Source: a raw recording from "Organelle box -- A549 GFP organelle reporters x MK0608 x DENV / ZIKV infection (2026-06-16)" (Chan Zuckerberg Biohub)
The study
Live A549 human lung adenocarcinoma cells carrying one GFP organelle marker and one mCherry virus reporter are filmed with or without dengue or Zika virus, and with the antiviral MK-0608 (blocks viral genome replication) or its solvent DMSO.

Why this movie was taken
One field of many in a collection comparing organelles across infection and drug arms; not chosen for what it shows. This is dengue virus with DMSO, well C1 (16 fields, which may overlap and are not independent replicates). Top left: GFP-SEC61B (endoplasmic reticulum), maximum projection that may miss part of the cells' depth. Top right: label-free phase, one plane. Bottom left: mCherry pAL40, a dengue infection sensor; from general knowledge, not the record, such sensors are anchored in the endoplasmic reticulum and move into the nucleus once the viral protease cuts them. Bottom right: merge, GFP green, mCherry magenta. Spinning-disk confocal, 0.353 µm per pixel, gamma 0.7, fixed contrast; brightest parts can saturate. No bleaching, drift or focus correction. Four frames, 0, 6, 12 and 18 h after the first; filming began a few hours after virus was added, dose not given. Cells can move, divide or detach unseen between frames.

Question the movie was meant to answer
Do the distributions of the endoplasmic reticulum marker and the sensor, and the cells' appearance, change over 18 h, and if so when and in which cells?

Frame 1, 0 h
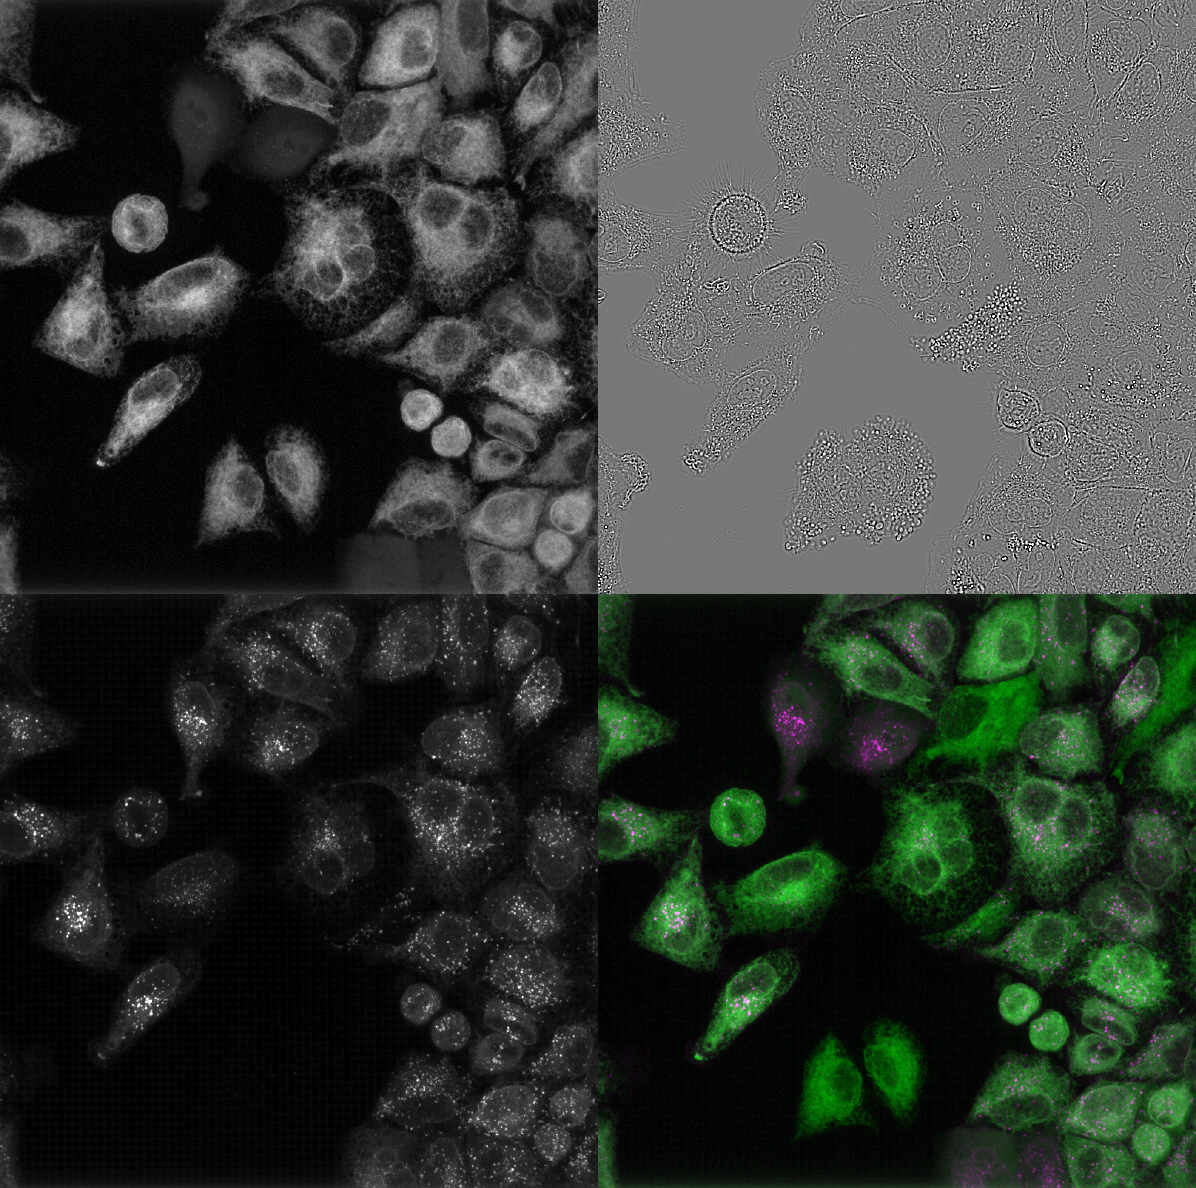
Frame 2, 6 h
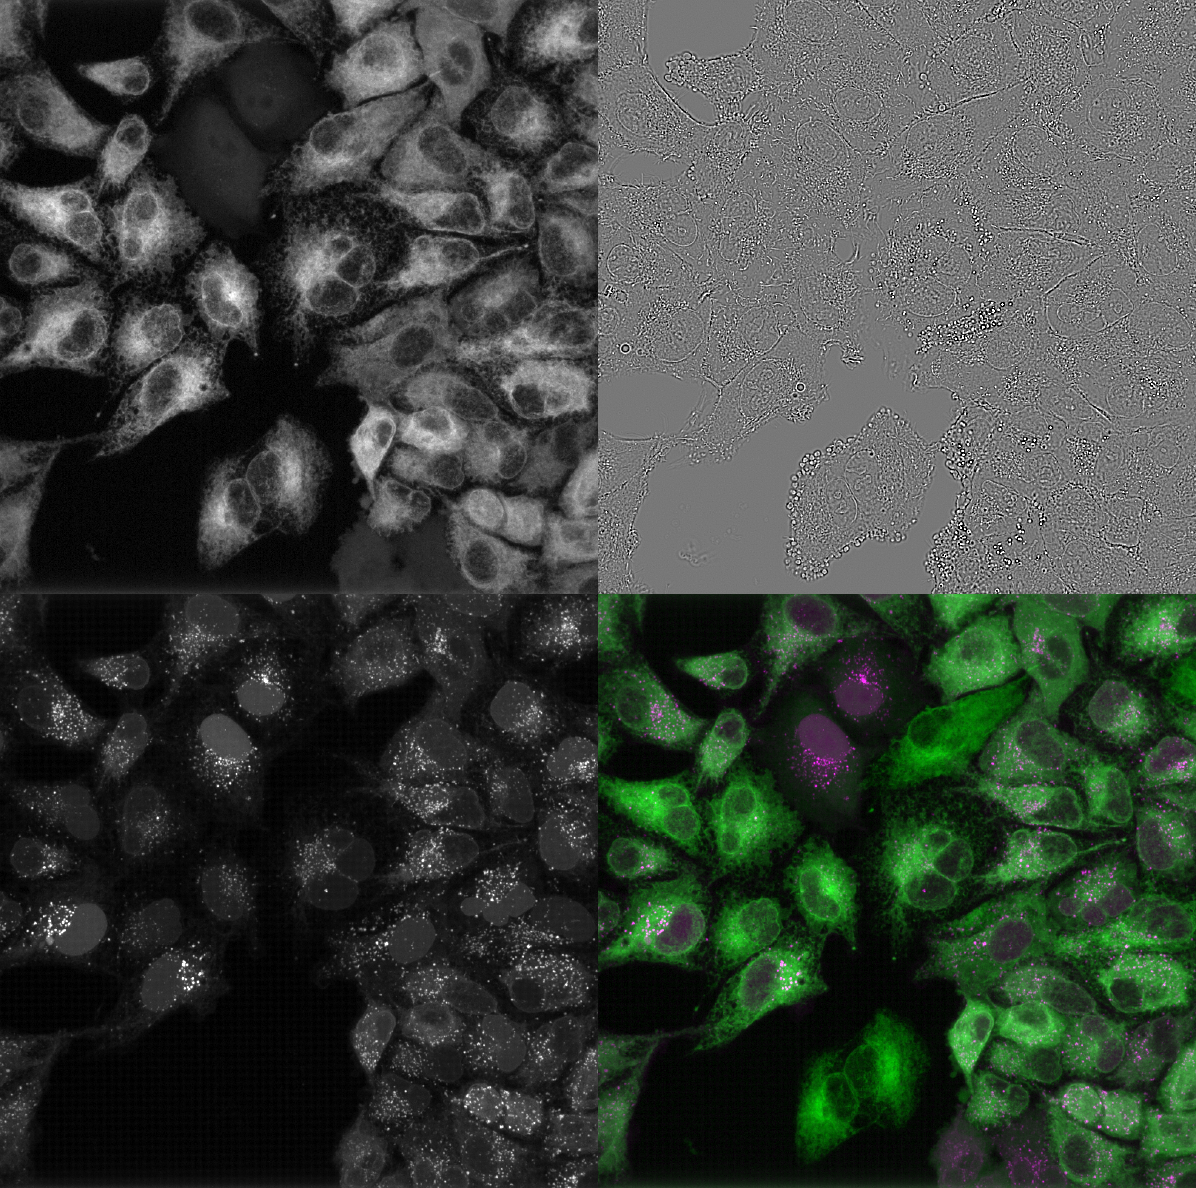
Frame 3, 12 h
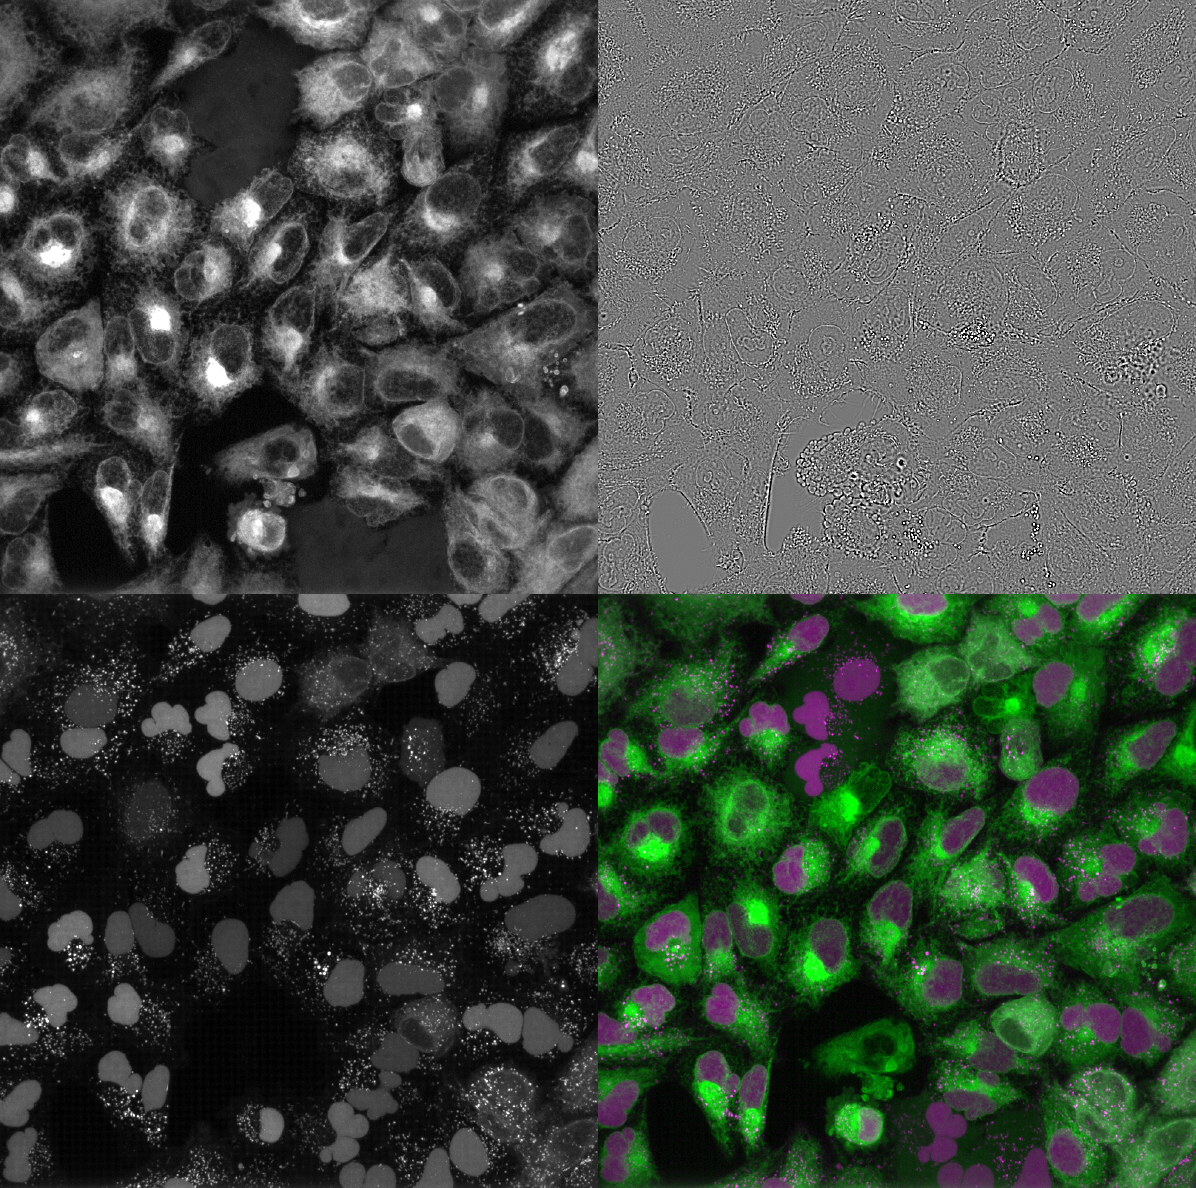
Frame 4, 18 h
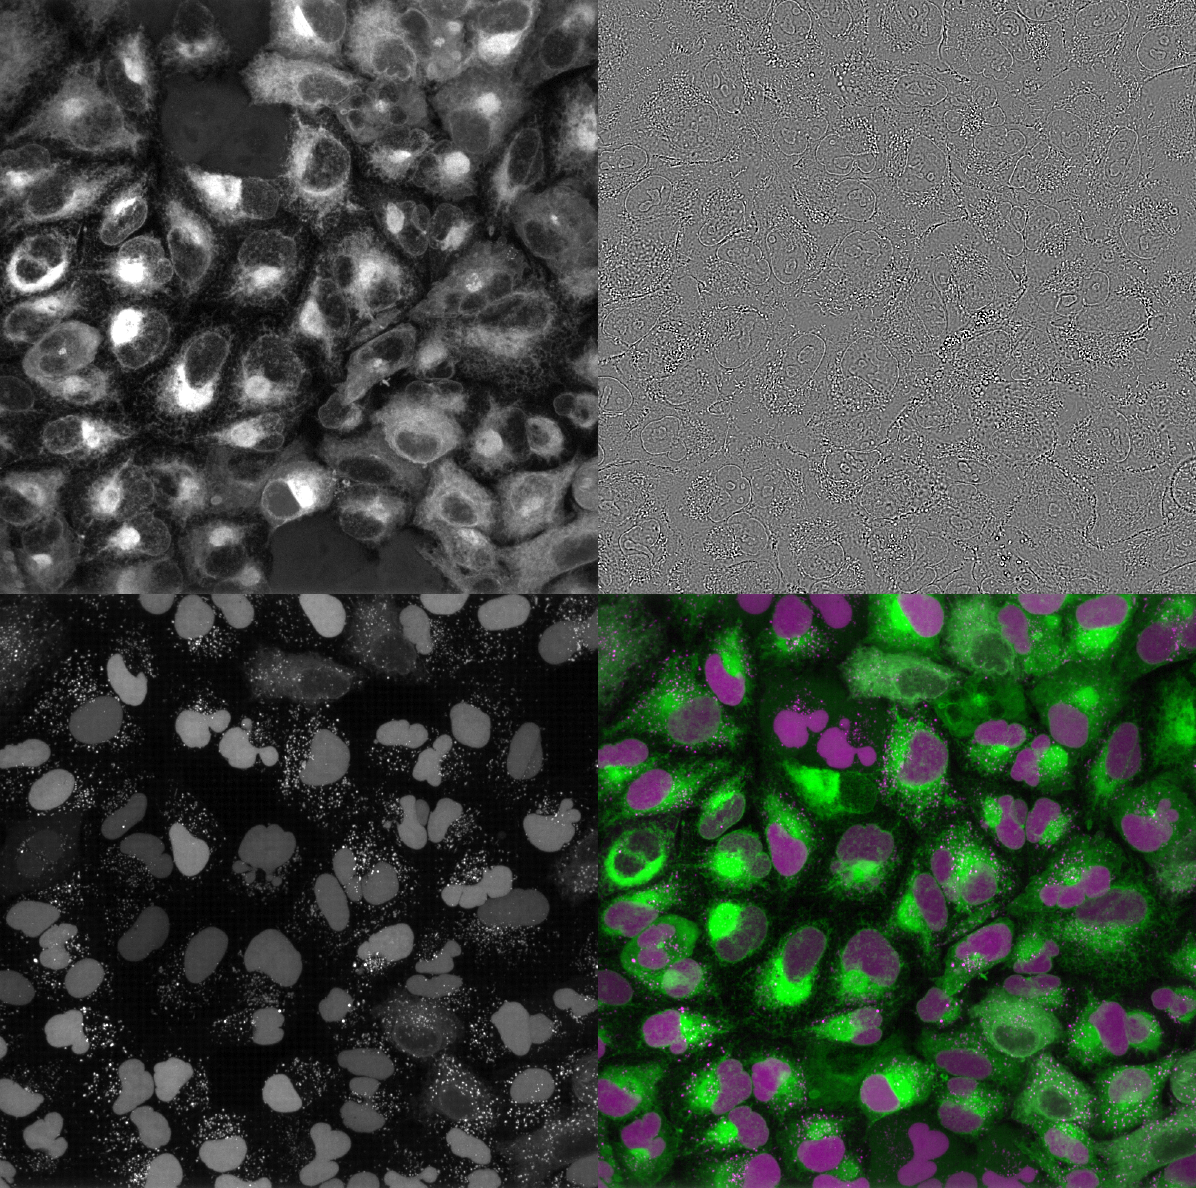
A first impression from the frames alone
Two adjacent lobed, budded nuclei appear where one smooth nucleus probably was, suggesting faulty division of an already converted cell. Seen: at 6 h the two upper SEC61B-poor cells have two smooth, filled nuclei. At 12 h the same SEC61B-poor area holds three nuclear bodies, one still round and two lobed and adjacent. At 18 h the lobed pair has rounded buds. Elsewhere lobed nuclei also often lie next to each other. Inference: a converted cell may have entered mitosis, missegregated and rebuilt two multilobed daughter nuclei, while the neighbour that did not divide stayed round. These cells show no bright SEC61B mass, although their low marker level could hide one. This makes abnormal mitosis a serious alternative to nuclei being dented by packed ER. Arrival of a third SEC61B-poor cell, or interphase lobing, is not excluded by 6 h sampling.

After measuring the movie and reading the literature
An infected cell probably divided into lobed nuclei
In one dengue-infected field, one of two followed cells with little ER marker probably divided after its infection sensor had entered the nucleus, leaving two lobed nuclei, but lobed nuclei also occur in drug-treated and uninfected cells, so the virus is not shown to be the cause.

What was not tested comes first. The film has no DNA or spindle channel, mitosis was not blocked, and the fate of mitoses was not counted in controls. Faulty chromosome segregation, and any role of the virus in it, are therefore untested.

A dengue-infected cell makes a protease that frees the red sensor, which then fills the nucleus. The reader noticed that, in two cells with little ER marker, one smooth red nucleus seemed to be replaced by two lobed ones. The pixels bear this out for 1 of the 2 cells. At 6 h each has one smooth nucleus; at 12 h there is one round nucleus and two adjacent lobed ones in the same dim area. The lobed two are smaller (145, 129 µm²) than the larger nucleus of 6 h (300 µm², puncta included) and alike in sensor level (341, 365; round one 263). At 18 h both read 395. I infer a division after conversion. But an unrelated lobed neighbour reads 325, so matching levels do not prove sisterhood, and dim cells at the top edge by 18 h show that another could have arrived.

Converted cells do seem to enter mitosis: 3 were noticed at 12 h, one in each of three fields of a single well, with the sensor spread and no nuclear outline. In 1 of 3 the successors are convincing: two equal lobed nuclei (289, 289), sum 596 against 647. In another the candidates sum to 755 against 652 and only one is clearly lobed; the third could not be resolved.

Evidence against the virus as cause is as strong. Lobed nuclei occur without bright ER masses in 2 of 2 MK-0608 fields and in the uninfected field, where the 1 probable mitosis followed also gave several nuclear lobes or nuclei. The lower dim group had several outlines before conversion. Two segmentations disagree on the lobed fraction: 26% against 26%, 39% against 20%. Lobed nuclei were paired above chance in 1 of 8 tests. Packed ER may dent nuclei after division, as masses sit in notches.

Could the images have made this? Projection can merge overlapping nuclei into false lobes, and some automatic counts suffer from that. For the focal pair, single-plane phase shows the same lobed outlines. Sampling every 6 h is the larger limit: linkage is inferred.

The record is silent. Zika virus is known to disturb mitosis in neural progenitors; ER is known to promote missegregation.

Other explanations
1. Packed ER dents interphase nuclei (about 20% as sole cause in the focal cells; may contribute elsewhere). For: bright masses lie in nuclear notches in many C1 cells, and at 18 h the second, mitosis-derived candidate pair also has bright masses in its notches, so denting after division could shape them. Against: no bright mass seen in the focal cells, though low marker could hide one and puncta sit in their notches; lobed nuclei without bright masses in 2 of 2 MK-0608 dengue fields.
2. A third SEC61B-poor cell moved in and both nuclei lobed in interphase (about 20%). For: 6 h gaps; dim nuclei at the top edge by 18 h; the sensor match is shared by an unrelated neighbour. Against: no other SEC61B-poor cell nearby at 6 h; both nuclei smaller than the 6 h nucleus.
3. Pre-existing lobed or multinucleate cells made visible by the sensor. True of the lower group and of one cell in another C1 field. Not for the upper pair, smooth at 6 h.
4. Infection raises the lobed fraction. Unresolved: 38/148 in C1 against 6/23 in D1, 26% each (one D1 field); 47/122 (39%) against 10/51 (20%), Fisher p = 0.02 (two D1 fields). One well per arm, nuclei not independent, sensor-positive nuclei only. Uninfected nuclei could not be scored this way, since their sensor is not nuclear.
5. Apoptotic budding: unlikely; cells stay flat through 18 h.

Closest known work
Nearest, opened at passages: PMC5180086. Zika virus in human neural progenitors, H2B-mCherry every 10 min, more multipolar spindles, lagging chromosomes and micronuclei than mock. Same: flavivirus and abnormal division. Differs: other virus and cell type, DNA seen, quantified against mock. Left as new here: only that dengue-infected A549 cells whose sensor has already converted appear to enter mitosis, with 1 of 3 followed convincingly to lobed nuclei.
PMC9066052 (opened at passages): ER around misaligned chromosomes promotes missegregation and micronuclei; cites Champion 2019 for ER tethered before mitosis giving multilobed nuclei (that paper not found or opened). No virus.
PMC10754076 (opened at passages): Zika virus gathers ER into a perinuclear compartment, like the bright mass here. No lobed nuclei or host division in the passages read.
PMC9640912 (opened at passages): dengue ER/nuclear protease reporter filmed every 20 min. No division or lobing in the passages read.
PMC3874736 (search result only): bluetongue virus and aberrant mitosis.
PMC11647624 (search result only): vimentin at the concave side of lobed cancer nuclei, an interphase route.

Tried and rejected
Paired-neighbour test: above chance in 1 of 8 frames tested, uncorrected; rejected as general support. Neighbour similarity in sensor level: 1 of 8 below 0.05 (p = 0.032, one C1 field at 18 h); not significant in the main movie at 12 h (p = 0.32). Lower SEC61B-poor group as a replicate: rejected. SEC61B level as a lineage fingerprint among dim cells: too close to separate. Third C1 mitosis: mask merged with neighbours. Large round nucleus at 12 h as mother of the second lobed pair: dropped, because the mitotic cell beside it fits better. Not done: fate of all mitoses in A1, B1 and D1; B1 not opened; lobed nuclei in A1 judged by eye only.

